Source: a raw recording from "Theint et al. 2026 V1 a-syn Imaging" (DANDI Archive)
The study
Lewy body dementias involve alpha-synuclein aggregates in cortical neurons and impaired visual perception. The authors inject primary visual cortex (V1) of Thy1-jRGECO1a mice with alpha-synuclein pre-formed fibrils, which seed aggregates, or a control solution, and image the awake mice through a cranial window over the following months.

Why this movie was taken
It is one of many recordings of spontaneous or visually evoked activity, not chosen for what it shows. Awake, head-fixed mouse 969, upper layers of V1, 5 months after injection; the file does not say which injection. Two-photon imaging of jRGECO1a, a red calcium indicator that brightens when neurons and their processes fire; it does not report aggregates. Left: fluorescence, fixed contrast. Right: same field, dF/F above each pixel's 30th percentile in this clip, 0% (black) to +60% (white), smoothed; faint flickering grain is photon noise. Pixels 1.1 µm. 150 frames, 0.4 s apart (4 raw frames averaged), 0 to 59.6 s, an excerpt of a longer recording. Rigidly aligned in plane; motion in depth remains and bleaching is uncorrected. By protocol, gratings drifting in one of 8 directions appear to the opposite eye for 1 s, with 3 s of gray between; onsets and directions are not in the file.

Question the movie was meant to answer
What activity occurs in this field while gratings are shown, where, when, and does it repeat?

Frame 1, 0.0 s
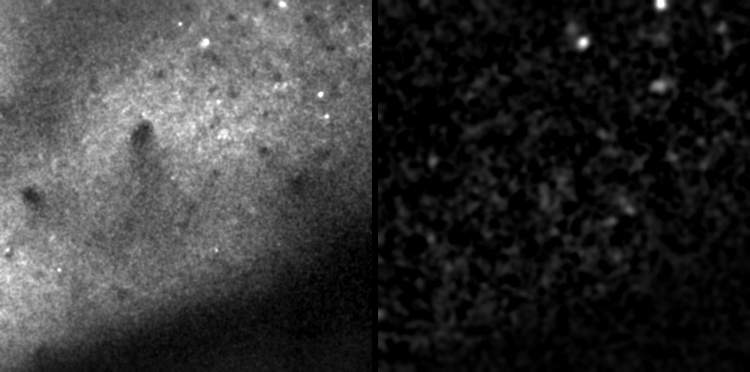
The upper layers of V1 in this awake mouse are mostly quiet, with a few small structures already active. In Thy1-jRGECO1a mice the indicator is mainly in excitatory pyramidal neurons (PMC6181368). When one of these cells fires, calcium enters through voltage-gated channels and binds the indicator, which brightens within tens of milliseconds. In these mouse lines somatic signals then halve in about 0.11-0.18 s after a visual response under anaesthesia (PMC6181368), so each 0.4 s frame blends several spikes. Most of the signal here is a diffuse haze of neuropil, the unresolved dendrites and axons. Small dark holes in it are probably unlabelled cell bodies or nuclei, and the larger dark gaps are probably blood vessels; the deep shadow along one side may be a big surface vessel or the window edge.

Two compact spots near the top are near or above +60% over their own baseline, and a patch below them is weakly raised; these are probably small somata or dendrites caught mid-transient. Other equally sharp spots show no dF/F, so they are at baseline now or are inert, such as indicator trapped in lysosomes, which is reported in these mice.

V1 neurons normally prefer particular grating directions, so different cells should respond on different trials, about 4 s apart. The recording asks whether that happens here, though one frame cannot separate evoked firing from spontaneous firing, and the injection is unknown.

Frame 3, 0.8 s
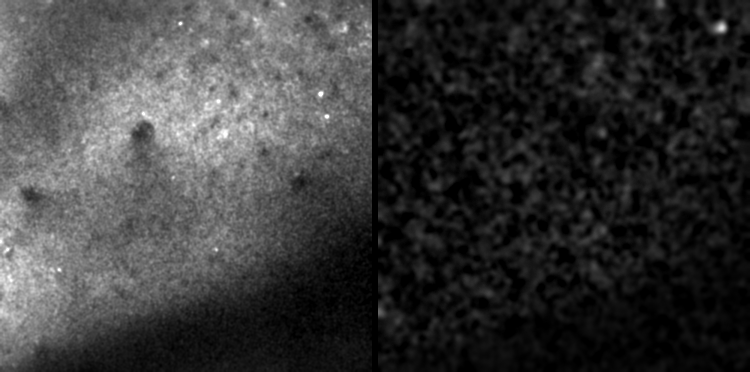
The two active structures fall back toward rest while a different one switches on, so firing here is sparse and staggered. One fades over both frame steps. The other, at the field's edge, is still about as bright at 0.4 s and keeps some 40% of its peak at 0.8 s. Since the indicator normally halves in under 0.2 s, the edge structure probably went on firing into the second frame rather than giving one short burst. The weaker patch is lost within one step, as expected when firing simply stops. By 0.8 s a compact spot near the upper corner, which glowed only faintly at 0.0 s, has lit strongly; it is probably a soma or dendrite that has just fired.

The neuropil shows at most a faint, diffuse lift near the level of the flicker, so there is no clear population response to a grating. The fine texture of the tissue is unchanged, which favours real activity over a shift in depth.

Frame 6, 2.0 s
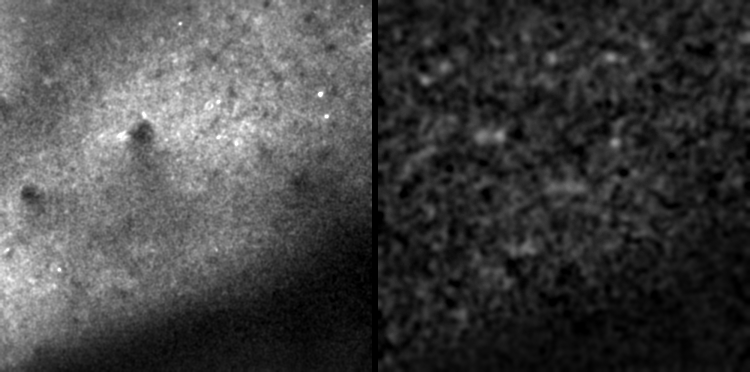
The network shifts from isolated firing to a broad, weak rise between 1.2 and 1.6 s. The corner structure active at 0.8 s dims at 1.2 s and is nearly gone by 1.6 s, fitting a brief bout of firing. At 1.6 s the neuropil brightens across the whole field within one frame, by about 8%, and several compact patches, probably somata or dendrites, rise with it. Such a shared lift would fit many axons and dendrites being driven together, by a grating or by arousal, which first depolarizes V1 in other work (PMC5883328).

By 2.0 s the lift persists, but most 1.6 s patches have faded and others appear, including a pair beside the central dark gap. The fine tissue texture stays the same through the rise, so this turnover is more likely different neurons and processes firing in turn than tissue moving through focus. A second event about 4 s later would help identify a grating response.

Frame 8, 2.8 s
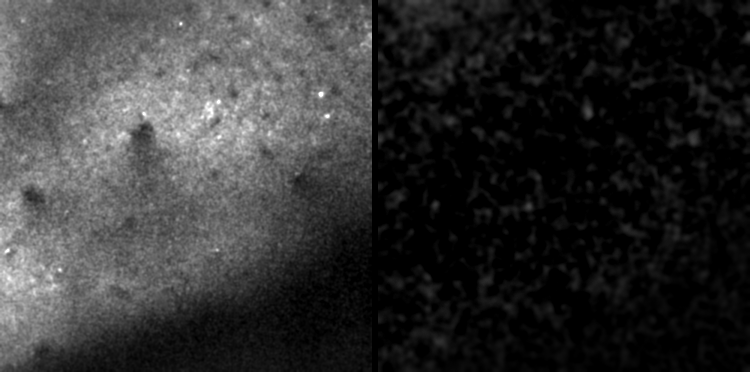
The broad lift in the neuropil ends: it weakens by 2.4 s, and by 2.8 s most of the field is back at its resting level. Counting from 1.6 s, it lasted about a second, which would suit a brief shared drive such as a grating, with axons and dendrites then clearing calcium. The last drop takes a single 0.4 s frame, which the indicator can follow easily, since it halves in under 0.2 s in these mice (PMC6181368). The tissue's fine texture is unchanged at 2.8 s, so a depth shift is not needed to explain the fall.

The pair beside the central dark gap fades by 2.4 s, while one compact spot brightens near the ring-like profiles and is much dimmer by 2.8 s. It is probably a soma or dendrite that fired briefly as the shared drive was ending. A single lift cannot prove a visual response.

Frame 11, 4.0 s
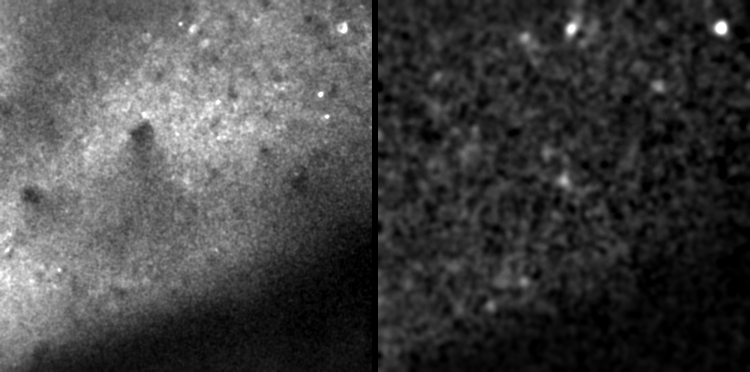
The cell near the upper corner fires again, about 3 s after its burst at 0.8 s and roughly twice as strongly, while the neuropil climbs back almost to its 1.6 s level. At 3.2 s the field is still close to baseline, although this cell already glows faintly. By 3.6 s it exceeds the dF/F range, and it is brighter still at 4.0 s, at about twice its usual brightness relative to its surroundings. Its bright rim around a darker centre and its width of about 11 µm fit a soma with indicator in the cytoplasm and little in the nucleus. The continued rise means that it kept firing through both frames. A second compact structure at the top switches on only by 4.0 s, with weaker patches elsewhere, so recruitment is staggered.

The neuropil lifts over both frames. This begins about 2 s after the 1.6 s rise, so the two cannot both be responses to grating onsets 4 s apart; one or both probably reflect spontaneous activity or arousal. The steady tissue texture argues against a change of depth.

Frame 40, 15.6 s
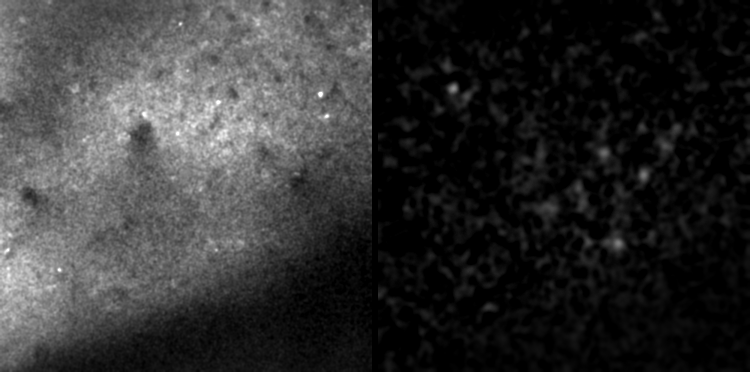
The shared neuropil drive now starts to come back at the grating interval, with extra lifts in between. After the rise at 1.6 s, the neuropil is raised at 5.2-6.0 s, makes its largest lift so far at 9.6-10.4 s, reaching about 14% above baseline, and rises again within one frame at 13.6 s. That spacing of about 4 s is what grating-driven input to many axons and dendrites would give. The lift at 11.6 s is about as strong as the one at 13.6 s but falls between these beats, like the one at 4.0 s, so spontaneous activity or arousal must add events. By 15.6 s the neuropil is quiet again.

The corner cell decays after 4.0 s and then stays silent. A compact structure in the dimmer tissue on the far side of the central dark gap behaves differently: lit faintly at 2.0 s, it lights again at 10.0 s and from 13.6 to 15.2 s, always with or just after the shared lift, as a visually driven neuron might. A second one beside it at 13.6 s becomes a partial ring by 14.0 s, probably the rim of a soma as its signal fades. By 15.6 s a separate spot and several weaker patches, probably somata or dendrites, are active in otherwise dark neuropil.

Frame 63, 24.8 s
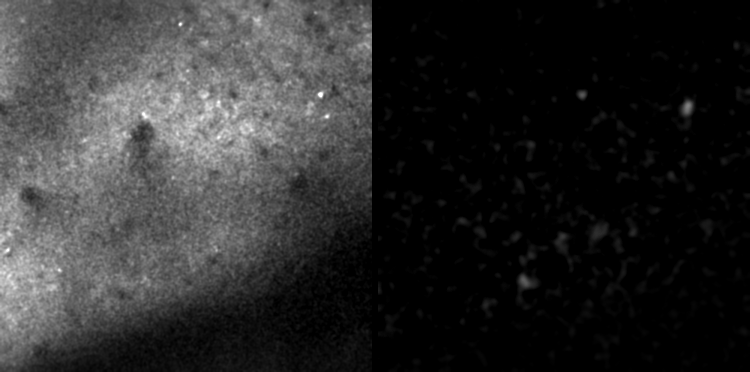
The shared drive keeps returning about every 4 s, and the strong corner cell fires again between two of these beats. Neuropil lifts at 18.0-18.8 s and again at 21.6-22.0 s extend the series at 1.6, 5.2-6.0, 10.0 and 13.6 s, which strengthens the case for a grating response. The structure in the dimmer tissue beyond the central dark gap lights with both lifts. A separate, one-frame lift at 16.4 s falls off the beat; in that frame the corner cell fires for the first time since 4.0 s, together with another small soma or dendrite nearer the centre. After the 18 s lift the neuropil drops sharply, to about 7% below baseline at 19.2-19.6 s, and after the next it stays slightly raised until 24.0 s, then dips at 24.4-24.8 s.

One structure beside the steady bright spots is active from 23.2 s, peaks at 23.6 s and fades relative to its surroundings through 24.8 s, fitting one bout of firing. Lower down, a structure lit at 21.2-21.6 s brightens again in the same place at 24.8 s. Since its earlier signal began a frame before the neuropil lift, it is not simply following the shared drive.

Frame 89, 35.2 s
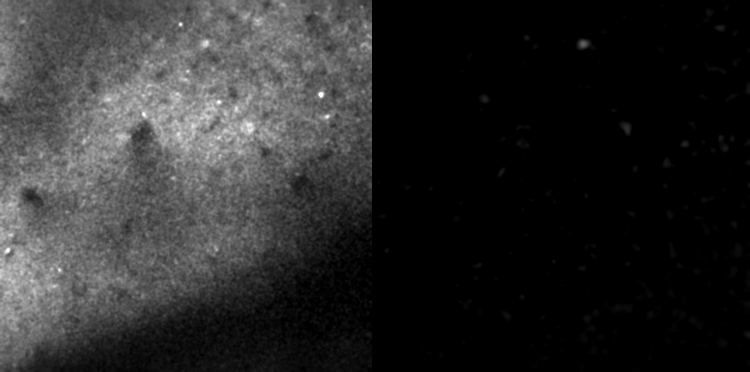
The neuropil is driven on three successive beats about 4 s apart, then falls to a low with only a few neurons or processes active. Lifts come at 25.6-26.0 s, 29.2-30.4 s and 33.6 s, and the last is the largest since 10.0 s. The neuropil stays near its resting level between 30.8 and 33.2 s, so the 33.6 s jump is a fresh event and not the growth of an earlier one. This spacing favours grating-evoked input to many axons and dendrites. Two small neighbouring sites at the field's edge take turns with the beats, one leading at 25.6 and 33.6 s and the other at 29.6 s, as processes with different direction preferences might.

By 34.4 s the lift is gone, and at 34.8-35.2 s the neuropil sits about 8% below baseline. The earlier sharp low at 19.2-19.6 s also followed a beat, and the fine tissue texture is unchanged in both, so suppression after the response is a better explanation than a depth shift.

The structure beside the central dark gap that was active at 2.0 s lights again at 34.0-34.4 s. At 35.2 s the spot near the top that was active at 0.0 s glows once more against dark neuropil.

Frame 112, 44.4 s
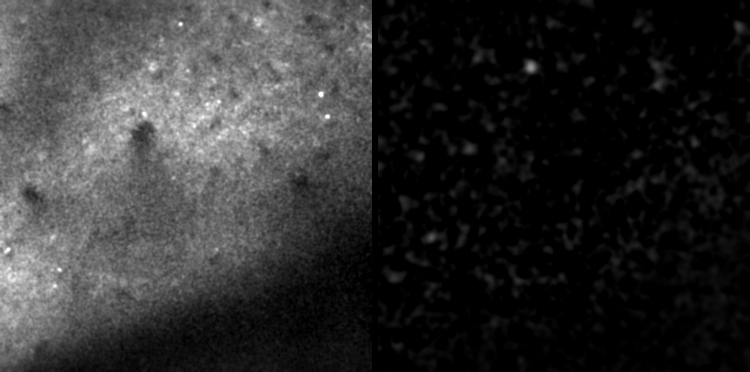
The grating rhythm continues but weakens, and stronger lifts now fall between its beats. At 38.0-38.4 s the neuropil rises mainly in the upper part of the field, with an edge site active; it then collapses to about 9% below baseline by 39.2 s. At 42.0 s there is another small upper-field rise, and the structure in the dimmer tissue beyond the central gap, which has brightened on most earlier beats, gives its strongest response so far at 42.0-42.4 s. These two events stay on the 4 s series.

The lifts at 40.8 s and, most abruptly, 43.6 s do not. The 43.6 s lift jumps within one frame from a low and is about twice as strong in the lower field as in the upper, unlike those on the beat, so it probably reflects spontaneous activity or arousal reaching different axons and dendrites.

Single sites take turns. One near the central dark gap is active at 40.0-40.8 s. Another toward the upper corner stays active through 41.6-42.8 s while the neuropil rises and collapses, showing local firing beyond the shared signal. A spot on the gap's other side peaks at 42.0 s and is mostly lost by 42.8 s. Several compact structures fire together with the 43.6 s lift, and by 44.4 s a different spot near the top leads.

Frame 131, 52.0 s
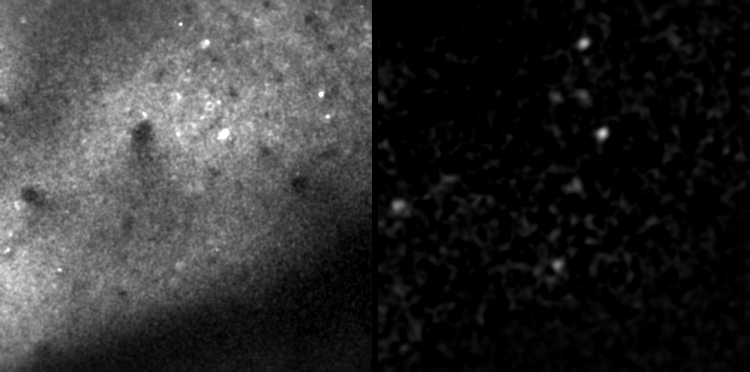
Individual neurons now fire strongly between the shared lifts, at sites that have fired before. Between the central dark gap and the top, a structure about 14 µm wide, the size of a soma, builds up from 47.2 s, exceeds or nears the dF/F limit at 48.0-48.4 s, is at half strength by 48.8 s and is gone by 49.2 s. It is the same site that was active at 40.0-40.8 s. A neighbour is active at 48.4-49.2 s, silent at 49.6-51.2 s and active more strongly at 51.6-52.0 s; it too fired earlier, at 16.4, 37.2 and 40.8 s. These times keep no constant relation to the 4 s beats, so spontaneous firing is the likelier reading.

The neuropil follows its own course. It lifts on the beat at 45.2-46.4 s and surges across the field at 50.0 s, with a smaller rise at 48.8 s, and is back at rest by 51.2 s. An edge site fires strongly with the 50.0 s lift, and the structure in the dimmer tissue beyond the gap follows at 50.4 s, so some sites do go with the shared drive. The neighbour's later firing occurs in quiet neuropil, so field-wide contamination cannot explain it.

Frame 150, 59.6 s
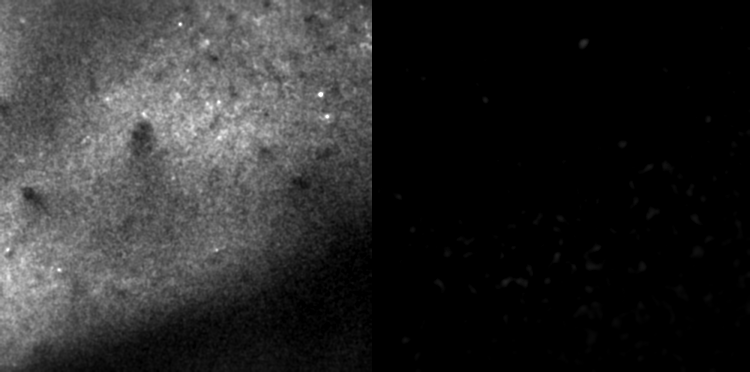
One neuron or thick dendrite fires yet again, between beats, and the neuropil then gives two lifts on the 4 s series around it before its deepest low. The lifts come at 53.6-54.4 s, weakly, and at 57.6 s across the whole field, and the edge site fires with both, as it did at 50.0 s. The neighbour active at 51.6-52.0 s lights again from 54.8 s, is strongest at 55.2 s and lasts until 56.0 s, when a structure right beside it joins in; both are largely dim by 56.8 s. Its last three bouts began about 3.2 s apart, not 4 s, and it starts more than 2 s before the 57.6 s lift, so it does not share that lift's trigger.

As the 57.6 s lift fades, two close sites in the dimmer tissue beyond the central gap brighten at 58.0 s. They stay equally bright relative to their surroundings at 58.4 s, while the neuropil falls, and are gone by 58.8 s. The brighter of them has lit on most earlier beats, which makes it the best candidate for a visually driven neuron.

From 58.8 s the neuropil sits 8-11% below baseline. Fine texture is unchanged, so this probably reflects a real drop in calcium in axons and dendrites, such as suppression after the response, more than a depth shift.

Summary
Excitatory neurons in this V1 field combine a shared drive paced at 4 s with sparse individual firing. Neuropil rises near 1.6, 5.6, 10.0, 13.6, 18.0, 21.6 s and onward to 57.6 s, mostly for about 1 s. The 4 s period is the strongest rhythm in the field. The lifts vary from about 14% above baseline (10.0 s) to barely visible (42.0 s) and are stronger in the upper field, averaging 5-7% along its top against about 2% in parts of the lower field. This suits grating-driven input to many axons and dendrites, followed by calcium clearance. Other lifts fall between the beats (4.0, 11.6, 16.4, 40.8, 43.6 s) and do not favour the upper field consistently; they probably reflect spontaneous activity or arousal.

Single sites, probably somata or dendrites, behave in two ways. Some follow the beat: one beyond the central dark gap brightens on nearly every cycle, and an edge site on some. Others recur off the beat: a corner cell at 0.8, 3.6-4.4 and 16.4 s, a site above the gap at 40.4 and 48.0 s, and its neighbour at 16.4, 37.2, 40.8, 48.4, 51.6 and 55.2 s. Neuropil often drops below baseline about 1.2-2 s after a beat begins (19.2, 34.8, 39.2, 43.2, 58.8 s). No lasting change in overall activity is evident.

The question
Partly answered. Shared activity repeats at the protocol's 4 s interval over 15 cycles, though weakly on a few, and far beyond chance, so it is very probably stimulus-locked. The same rhythm appears in two other grating recordings, one from this mouse a month earlier, and is absent when this mouse faced a black screen. Of about 200 active sites, roughly a sixth vary with the 4 s cycle, against about 1% expected by chance; most of the clearest peak during the lift. Compact events as a whole are spread evenly over the cycle, so most individual firing seen here is not locked to the grating. Tissue position and fine texture do not follow the cycle, which argues against stimulus-locked movement. The lift is several times smaller in the dark shadow than in bright tissue, which argues against screen light reaching the detector. Without onset times and directions, tuning and latency cannot be assigned. The movie cannot show any effect of alpha-synuclein.

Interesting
1. The edge site responds most strongly on three consecutive late beats (50.0, 54.0, 57.6 s), while an adjacent spot leads near 17.6 and 29.6 s. These are probably neighbouring processes with different tuning or changing gain. High confidence in the variation, low in the cause. Test: align many trials to direction, with volumetric imaging.

2. The strongest off-beat cells recur at irregular intervals, and the neighbour's last three bouts began about 3.2 s apart. An offset response should keep a fixed delay, so spontaneous or state-related firing is likelier. Moderate confidence. Test: vary grating and gray durations, and record a matching period without stimuli.

3. Neuropil dips of 7-11% nearly all come at the same point in the cycle, after the lift. Small, constant bright spots keep their absolute brightness within a few percent in these frames, while the neuropil around them falls by about 9%. Loss of focus or absorption by blood should have dimmed both, so suppressed input after the response is the likeliest cause. Moderate confidence, since a small contribution from movement cannot be excluded. Test: record a calcium-insensitive fluorophore, pupil and running together.

